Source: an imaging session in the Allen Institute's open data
# Inhibitory cells in visual cortex drop when a mouse catches a change, then slowly climb back

A mouse watched a grating and earned water by licking when it turned. After each success, much of the inhibitory network in its visual cortex dropped within two seconds and then took a long time to return. When the next grating stayed on the screen for 20 seconds, 39% of the recorded inhibitory neurons grew more active and only 9% faded. The climb gathered pace after about ten seconds, later than many experiments keep a stimulus on. A new picture alone did not reset it: once the mouse ignored the changes, the same cells stayed high as long as it ran.

The population also kept a steady record of which grating was showing, even telling apart two of the same orientation. Late in the hour the mouse came to rest. Most of the cells then fell quiet, a superficial minority slowly grew active, and the network began to pulse about three times a second.

## The cells, the task and the mouse

Cortical inhibitory neurons come in several families. Parvalbumin (PV) cells inhibit the cell bodies of excitatory neurons, and somatostatin (SST) cells inhibit their dendrites. VIP cells mainly inhibit SST cells, which inhibit them in return. Neurogliaform cells and their relatives dominate layer 1. More activity in inhibitory cells therefore need not mean more inhibition of excitatory cells.

Here all the families carried the calcium indicator jGCaMP8s, so any family name given to a group below is a guess. The recording follows 436 cell bodies for an hour in the primary visual cortex of one young adult female, head-fixed on a running disc. They lay in eight planes, 38 to 318 µm deep, under a patch of cortex 400 µm wide. Activity is given as ΔF/F, the fractional rise of fluorescence above baseline. No pupil or eye measurements were available.

The mouse was at an early stage of training in change detection. A stationary grating stayed on the screen and now and then turned by 90 degrees. A lick within a second of the turn earned water, and a premature lick postponed the turn. There were four gratings: two vertical and two horizontal, with the members of each pair (A and B) half a turn apart. Which pair was vertical is taken from the usual convention for these stimuli.

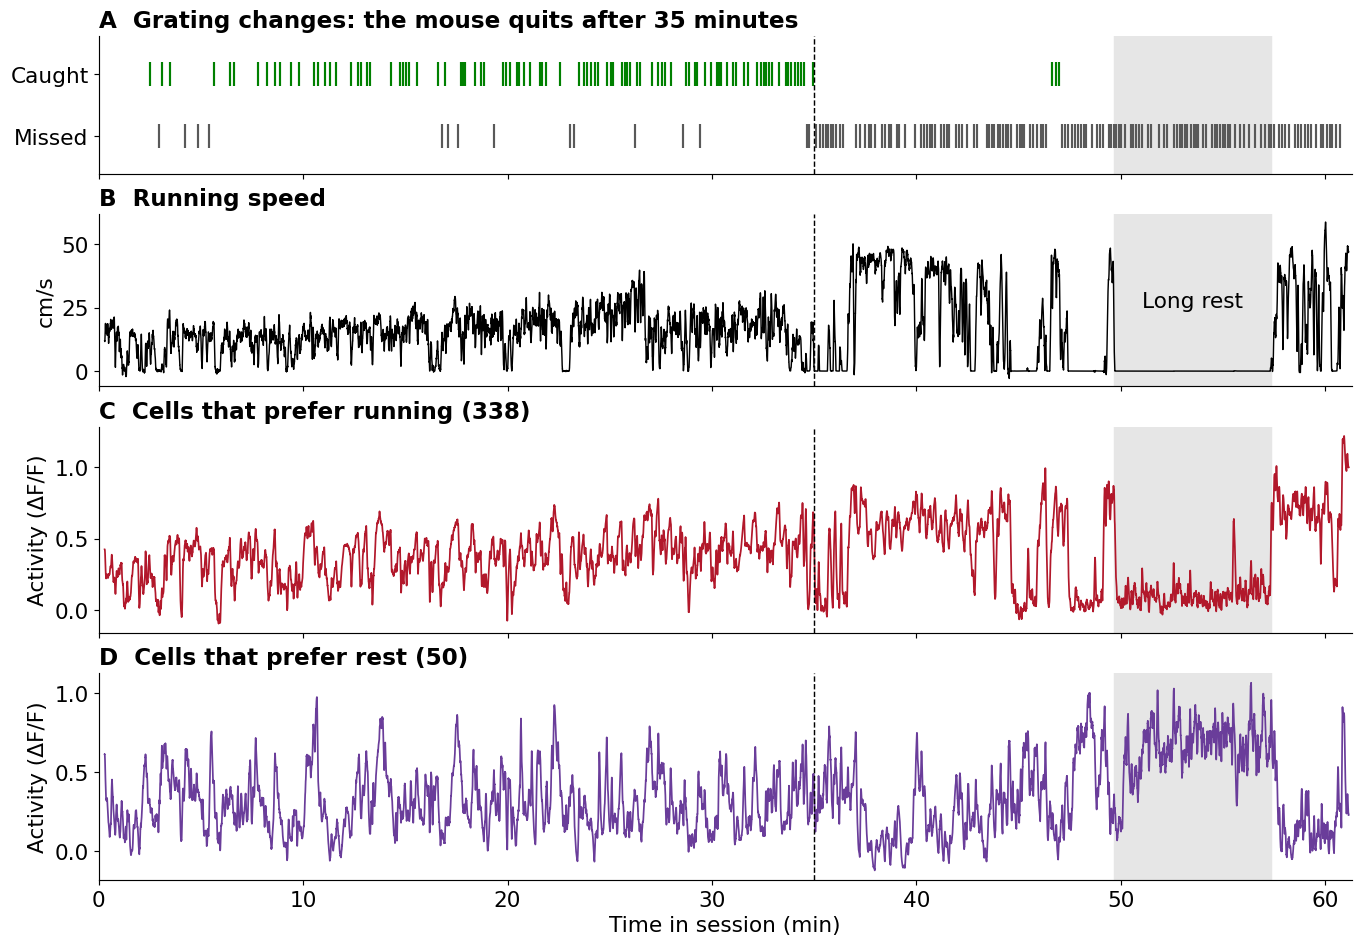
For 35 minutes the mouse ran at about 15 cm/s and worked (panels A and B). It caught 96 of 111 changes, typically in 0.55 s. It was also impulsive, licking on 8 of 19 sham changes and cutting short 79% of its trials. This impatience kept some gratings on the screen for up to 70 s and so exposed the slow behaviour of the cells. Then, after about a millilitre of water, it quit, and caught only 3 of the remaining 141 changes. It spent that time alternating between fast running and stillness, including one rest of nearly eight minutes.

## 1. Two in five cells climb during a long wait

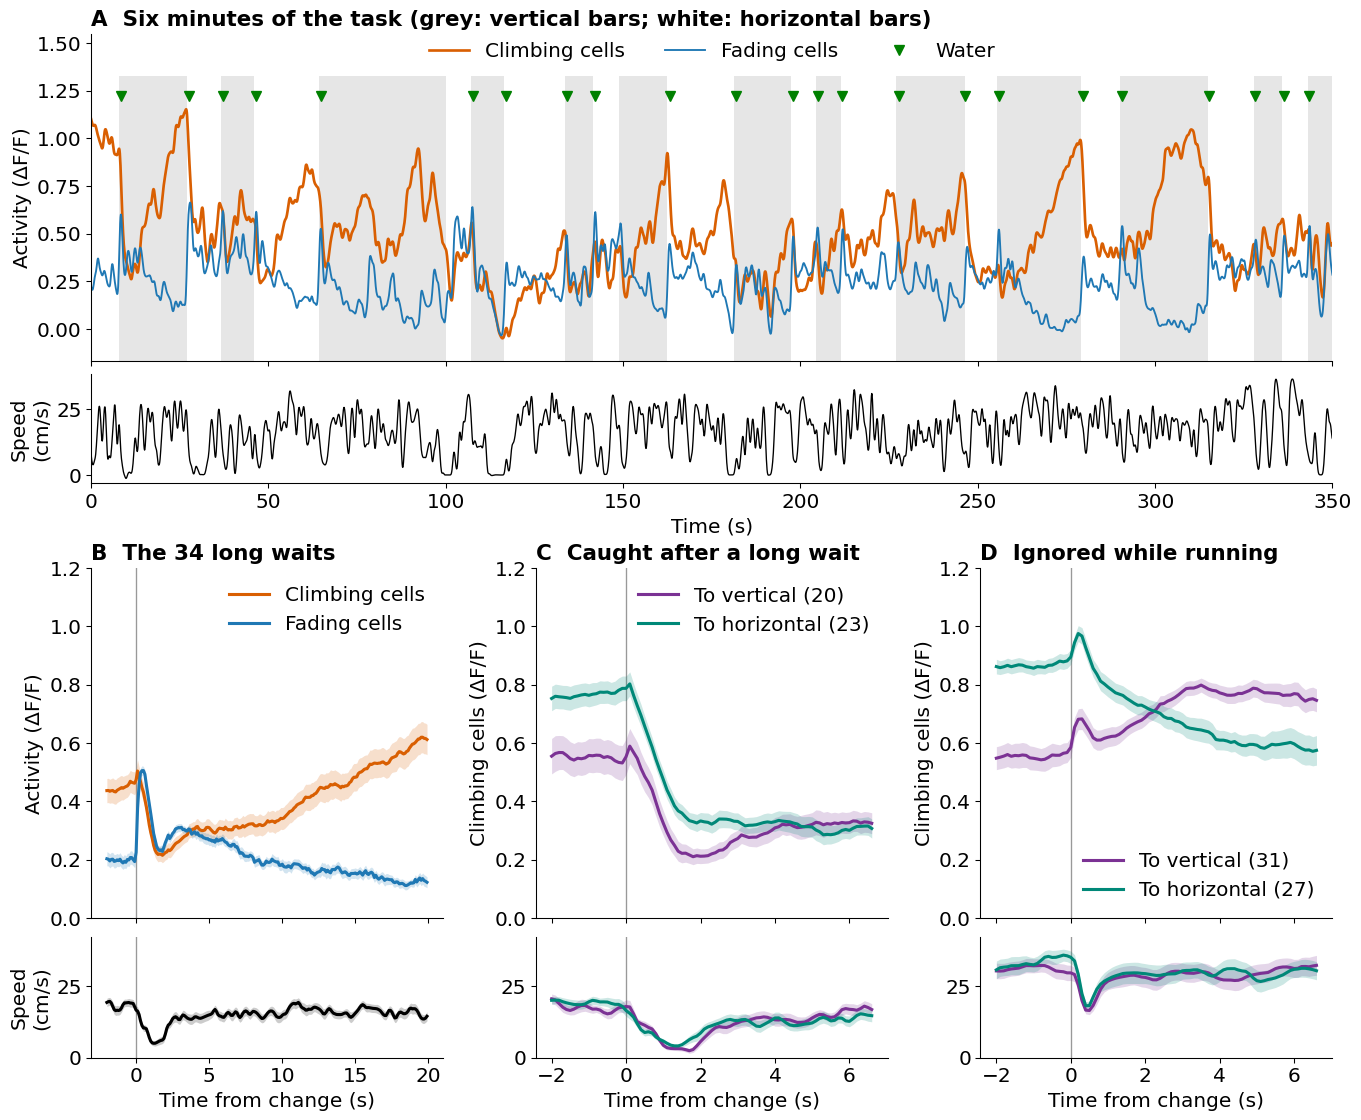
During the task, 34 gratings lasted at least 20 s, and 30 of these waits began with water. Between an early stretch of the waits (4 to 8 s) and a late one (16 to 20 s), 170 cells became reliably more active. Their mean activity rose from 0.31 to 0.56 (panels A and B). Waits placed at random times almost never yielded a single such cell, and cells picked on half of the waits rose in 27 of the 34 waits when tested on the other half. Climbing cells occurred at every depth, making up 31 to 48% of each plane.

They also moved as a group. With the effects of grating, elapsed time, running and licking set aside, two climbing cells still had a correlation of 0.35, against 0.18 for the average pair.

Movement explains only part of the climb. Speed hardly differed between the early and late stretches (15.0 and 15.7 cm/s), and licking did not increase. Two thirds of the rise remained after allowing for recent running and licking, although the rise was smaller in waits during which the mouse slowed. The cell bodies brightened by 9% and the tangle of fibres around them by 4%, so the signal was not simply borrowed from their surroundings.

These were nonetheless cells that depend on running. Of the 170, 161 preferred running to rest, when they averaged only 0.09. They also favoured vertical bars. At 11 to 14 s into a wait they stood at 0.53 under vertical gratings and 0.34 under horizontal ones.

Other work offers a candidate. VIP cells are driven by running and suppressed by high-contrast gratings (Millman et al., 2020). In keeping with this, the climbing cells reached their highest sustained level of the hour, 1.41, when the gratings ended. That happened only once, however, and the period before the first grating raised them very little.

## 2. A small group answers the change and then fades

Forty cells ran the other way, halving from 0.25 to 0.13 over the same waits. These cells were strong detectors of the change itself. They jumped by 0.28 within 0.4 s of a new grating, whereas the climbing cells moved by 0.02. They also faded after changes that brought no water, as expected of adaptation to the picture.

Fading cells lay mainly in two tiers. They made up 18% of the cells in the top two planes, in and around layer 1, and 13% in the deepest two. Between 117 and 237 µm they were only 3%.

It is tempting to see a seesaw in which fading SST cells release climbing VIP cells. The moment-to-moment fluctuations give this only weak support. Once the shared effects of stimulus and behaviour were set aside, the deep fading cells were modestly opposed to the climbing group (correlation about −0.2). The superficial ones actually rose and fell with it (+0.30). The two tiers may be different kinds of cell, and only the deep tier behaves like a possible brake on the climb.

## 3. A caught change resets the climb, but an ignored one does not

After a wait longer than 14 s, a caught change dropped the climbing cells from 0.66 to 0.29 within 1.5 s, and they fell whichever way the bars turned (panel C above). They were still down four to seven seconds later in 41 of 43 cases, by which time the mouse was running again at three quarters of its earlier speed. Short, unrewarded bouts of licking late in a wait left the cells as active as before. So did 21 brief slowdowns in mid-wait.

A new picture was not enough either. Across 58 changes that the running mouse ignored after quitting, the cells averaged 0.70 beforehand and 0.69 four to seven seconds later. They simply moved to the level that suited the new grating (panel D). A turn to vertical raised them from 0.55 to 0.77, and a turn to horizontal lowered them from 0.87 to 0.59. The mouse usually ran faster by then, but the reset was also absent in 17 changes at speeds like those of the task.

The climb therefore looks mainly like recovery from a suppression that begins when the mouse acts on a change. Water itself may not be the trigger. On eight changes the mouse licked too late to earn any, and the cells still dipped from 0.53 to 0.30. Reward, its expectation and the act of stopping to drink cannot be separated here.

Visual adaptation may add to the climb. During a ten-second drifting grating, VIP and PV cells grow more responsive while most SST cells weaken, with time constants of about 4 to 8 s (Heintz et al., 2022). Here, though, the climb after an unrewarded change was about half the usual size and statistically uncertain, resting on 11 waits.

The mouse's reaction time was 0.55 s after short and long waits alike, and the height of the climb did not predict whether it would catch the change. VIP cells are known to ramp up before expected images in trained mice (Garrett et al., 2020), but nothing here shows that this much slower climb prepares the animal to respond.

## 4. The cells tell apart gratings of the same orientation

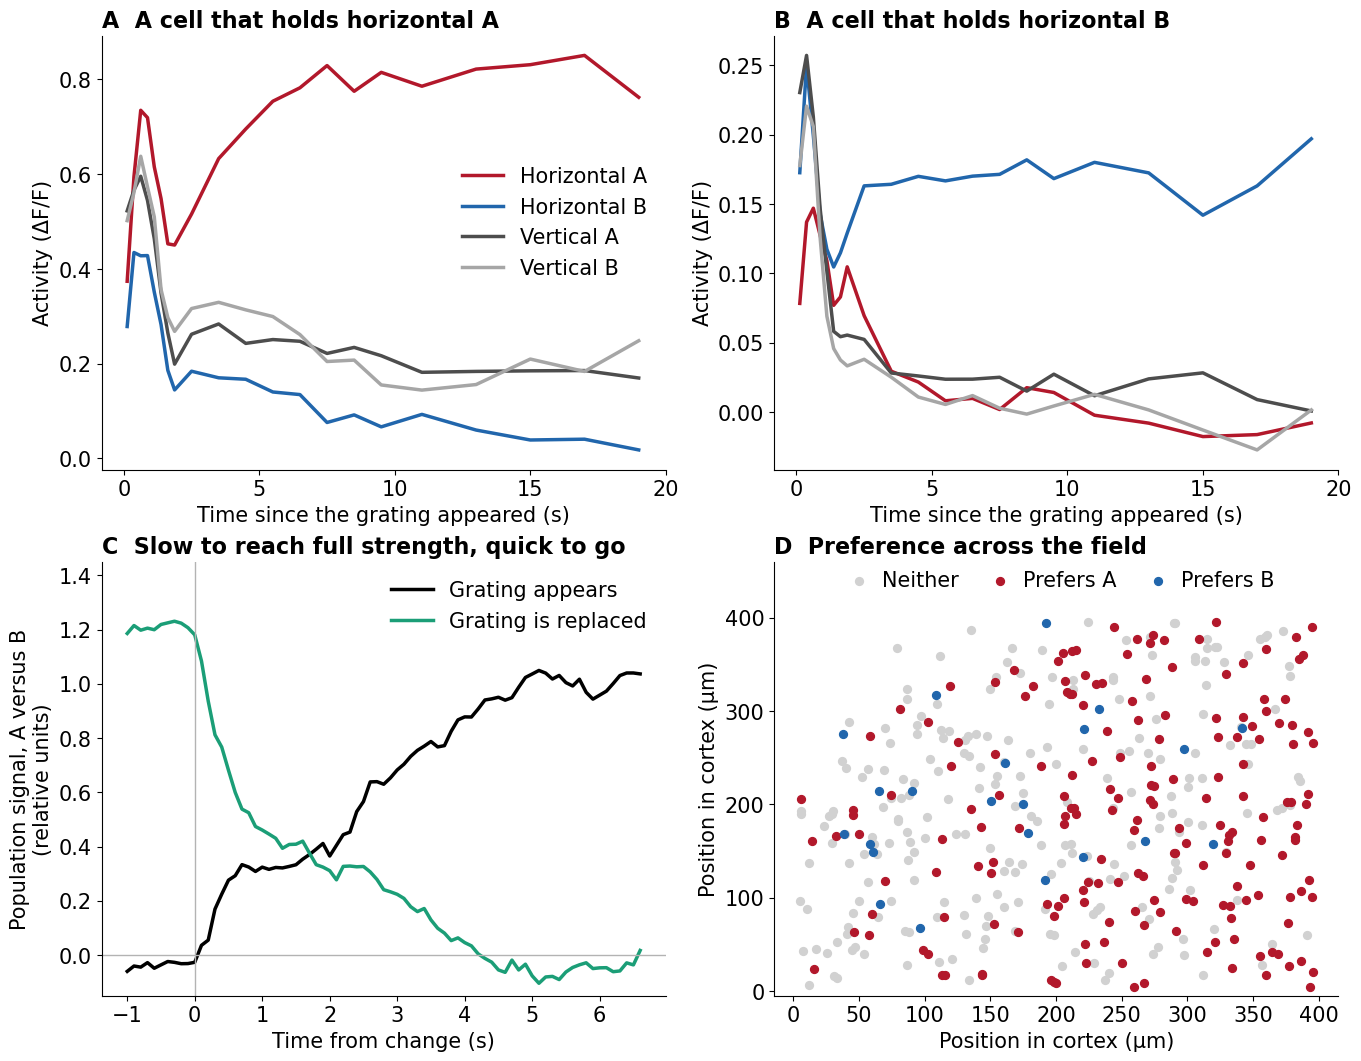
Inhibitory cells are often described as broadly tuned poolers of local activity. Three to seven seconds after a change in the task, 315 cells (72%) distinguished among the four gratings. Some held their preference for as long as the grating stayed (panels A and B show two of the clearest). On trials it had not been trained on, a readout of the population named the grating 90% of the time at about 6 s and 88% of the time at 18 to 20 s, where chance is 25%.

The surprise is what the cells distinguished. The two horizontal gratings have the same orientation and presumably differ only in where the light and dark bars fall. Even so, 207 cells (47%) told them apart, and 155 did so after allowing for the surrounding fibres, running and drift. Only 50 to 60 cells separated the two vertical gratings. Horizontal was told from vertical by 134 cells in the task, and during later running this became the commoner distinction.

The difference between horizontal A and B appeared at once: the readout named these gratings 93% of the time within half a second. But it was slow to reach full strength and quick to go (panel C). In the first second it had about a quarter of the strength it reached at six seconds. It took 2.4 s to get halfway, or 1.5 s when the mouse ran on without stopping to drink. When the grating was replaced, it halved in under a second and vanished within about five, with no clear negative afterimage. A sluggish indicator would slow the fall as well as the rise, so the slow growth probably belongs to the cells or their inputs.

Much of this signal was shared across the neighbourhood, as pooling would predict. Nine in ten of the selective cells preferred A, and the surrounding fibres alone named the grating as well as the cells did. Horizontal A was preferred by 20% of cells in the third of the field at one side and by 57% at the other (panel D), and the fibres showed the same gradient more strongly. The likely cause is the map of visual space: neighbouring cells look at the same bar and share sustained input about its brightness or its edge.

The overall bias was not fixed, however. A was also favoured at rest, but most of the cells that were selective during later fast running preferred B, although the cells largely kept their order of preference (correlation 0.75).

Why should horizontal bars be held better? Head-fixed mice move their eyes mostly sideways (Zahler et al., 2021). Such movements would shift vertical bars across the retina and leave horizontal ones in place. Without eye measurements this remains a guess.

## 5. The cells keep reporting changes after the mouse quits

The mouse's failure in the last 25 minutes was not a failure of these cells to see. Their fluorescence began to rise within about 50 ms of a change, and sham changes moved none of them. A change excited 66% of cells while the mouse worked, 79% while it ran without working and 81% while it rested. The mean responses were 0.09, 0.17 and 0.13. Largely the same cells responded in all three states, and the deepest responded most.

A readout trained during the task still named the grating on 94% of later running trials and 89% of resting trials, once each state's overall level and scale of activity were allowed for. Even within the task, the 15 missed changes evoked about the same early response as the caught ones (0.08 and 0.09).

The animal's legs agreed with its cortex. On 49 of 59 ignored changes during running, the mouse briefly braked. Its mean speed fell from 32 to 19 cm/s in about half a second, while sham changes had almost no effect. It also did not lick after any of 13 free drops of water. The change still reached the motor system, but water had apparently lost its value. Satiety acting beyond primary visual cortex is the simplest explanation.

## 6. Rest slowly recruits a superficial minority

After the mouse quit, 338 cells (78%) were more active during running than during rest. Mean activity over all cells was 0.55 in running and 0.16 at rest. This much is expected, since running excites all three major inhibitory families when a visual stimulus is present (Pakan et al., 2016).

Fifty cells (11%) did the reverse, tripling from 0.19 during running to 0.58 at rest (panels C and D of the first figure). They were concentrated near the surface, making up 22% of cells in the top two planes and 3% in the deepest two. Only two of them were climbing cells.

They did not simply switch on when the wheel stopped. In each of the three longest rests they first dipped along with the other cells, to between 0.12 and 0.31. By 30 to 40 s they had risen to between 0.52 and 0.72. The running cells, in contrast, lost most of their activity within ten seconds and stayed low. A shift of focus when the animal stops would act at once and could not easily produce this delay.

These cells probably follow a slow decline in arousal, perhaps as acetylcholine or noradrenaline falls. They are not pure markers of rest: during the task they were more active in running (0.32) than in the brief pauses (0.19). Molecularly identified recordings have found rest-preferring cells among PV basket cells, some neurogliaform cells and a layer 1 type of VIP cell (Bugeon et al., 2022). The shallow position of this group makes the last two attractive candidates.

## 7. At rest the network pulses together

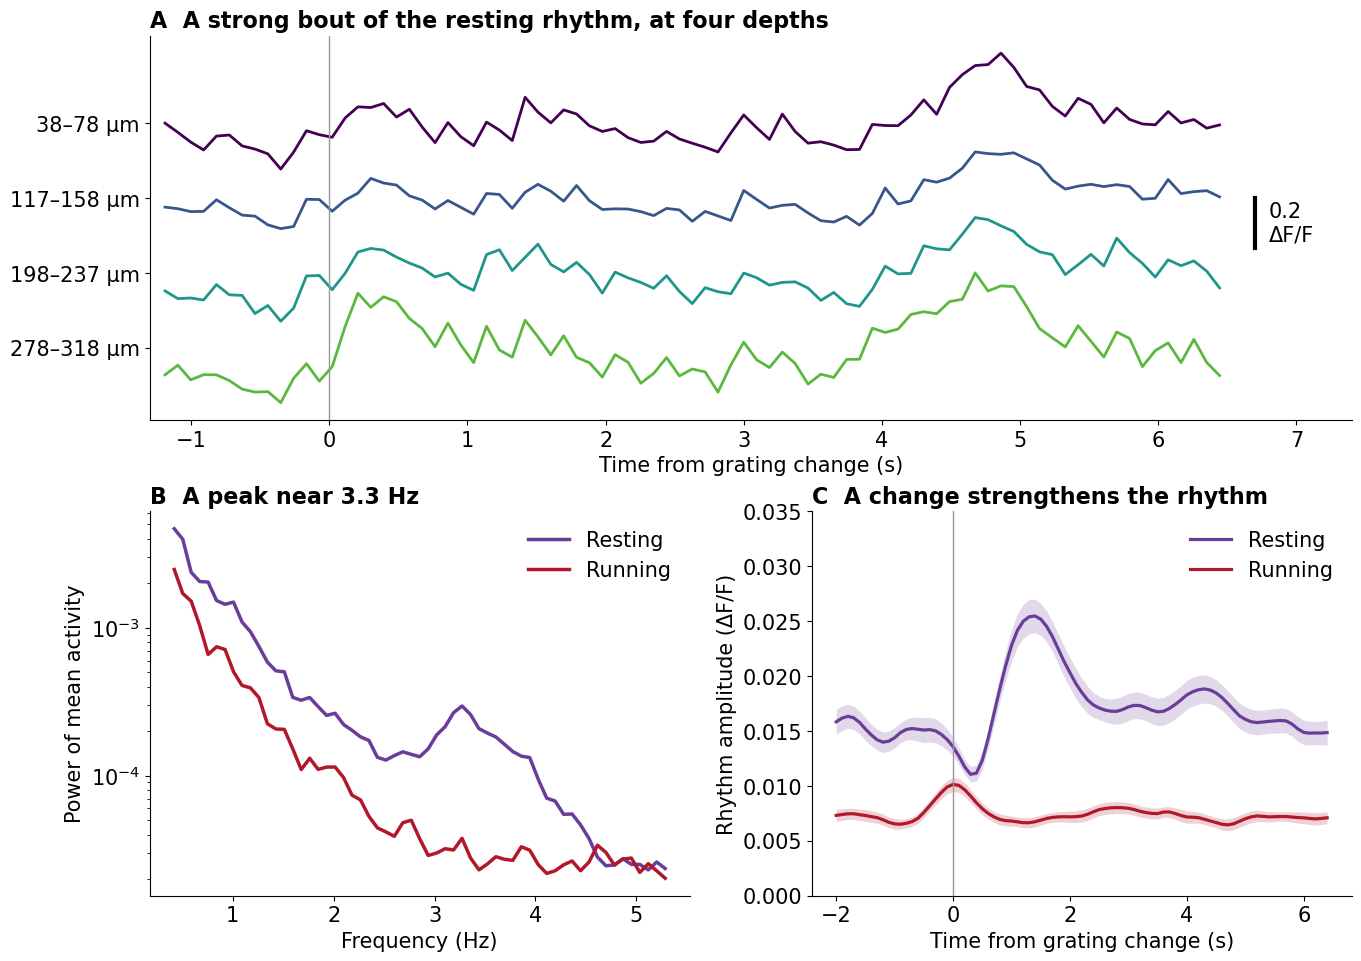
During the long rest, the population developed a rhythm peaking near 3.3 Hz (panels A and B). Power between 3 and 4 Hz was 6.5 times that during running, although mean activity was far lower. In all, 339 cells (78%) followed the rhythm, most of them loosely. They included all 50 rest-preferring cells and 92% of the deepest cells. The surrounding fibres pulsed too, but about 270 cells still followed the rhythm with that signal fully removed. Cells with stronger responses to a grating change followed it more closely (rank correlation 0.54).

Fast fluctuations in general became more widely shared. The mean correlation between cells in different planes rose from 0.04 during running to 0.15 at rest. It barely depended on distance, being 0.16 for near neighbours and 0.13 for cells more than 300 µm apart.

A resting mouse breathes at a similar rate, so tissue movement is an obvious rival, but two observations count against it. First, movement should brighten some cells while dimming others, yet all 339 cells rose in the same half of the cycle. Second, the rhythm depended on the picture. It grew by 56% one to two seconds after a change (panel C) and was 28% stronger under horizontal than under vertical bars. Neither effect appeared during running.

Visual stimuli are known to set off oscillations of about 5 Hz in the visual cortex of awake mice, particularly once they are familiar (Gao et al., 2021). The rhythm here may be a slower relative. A plausible source is the loop between thalamus and cortex, which tends to burst when arousal is low. That would explain why the most visually driven cells follow it best.

## What this session suggests

In this one mouse, the same grating met very different inhibitory networks depending on what the animal was doing and had just done. A new grating recruited brief responses, strongest in deep cells. Catching it suppressed a large, coordinated group of running-driven cells, which then climbed back over some 20 seconds. Prolonged rest brought out a separate superficial group and a shared rhythm. The identity of the grating could be read from the cells in every one of these conditions.

If the climbing cells are largely VIP cells, their return could gradually free excitatory neurons from inhibition as the mouse goes back to watching. Against this, reward excited most VIP cells in mice learning an auditory task (Szadai et al., 2022), the opposite of the drop seen here. If many are PV cells, each success could instead open a spell of weaker inhibition. Choosing between these guesses needs the molecular identity of the cells, and long gratings shown with and without reward.

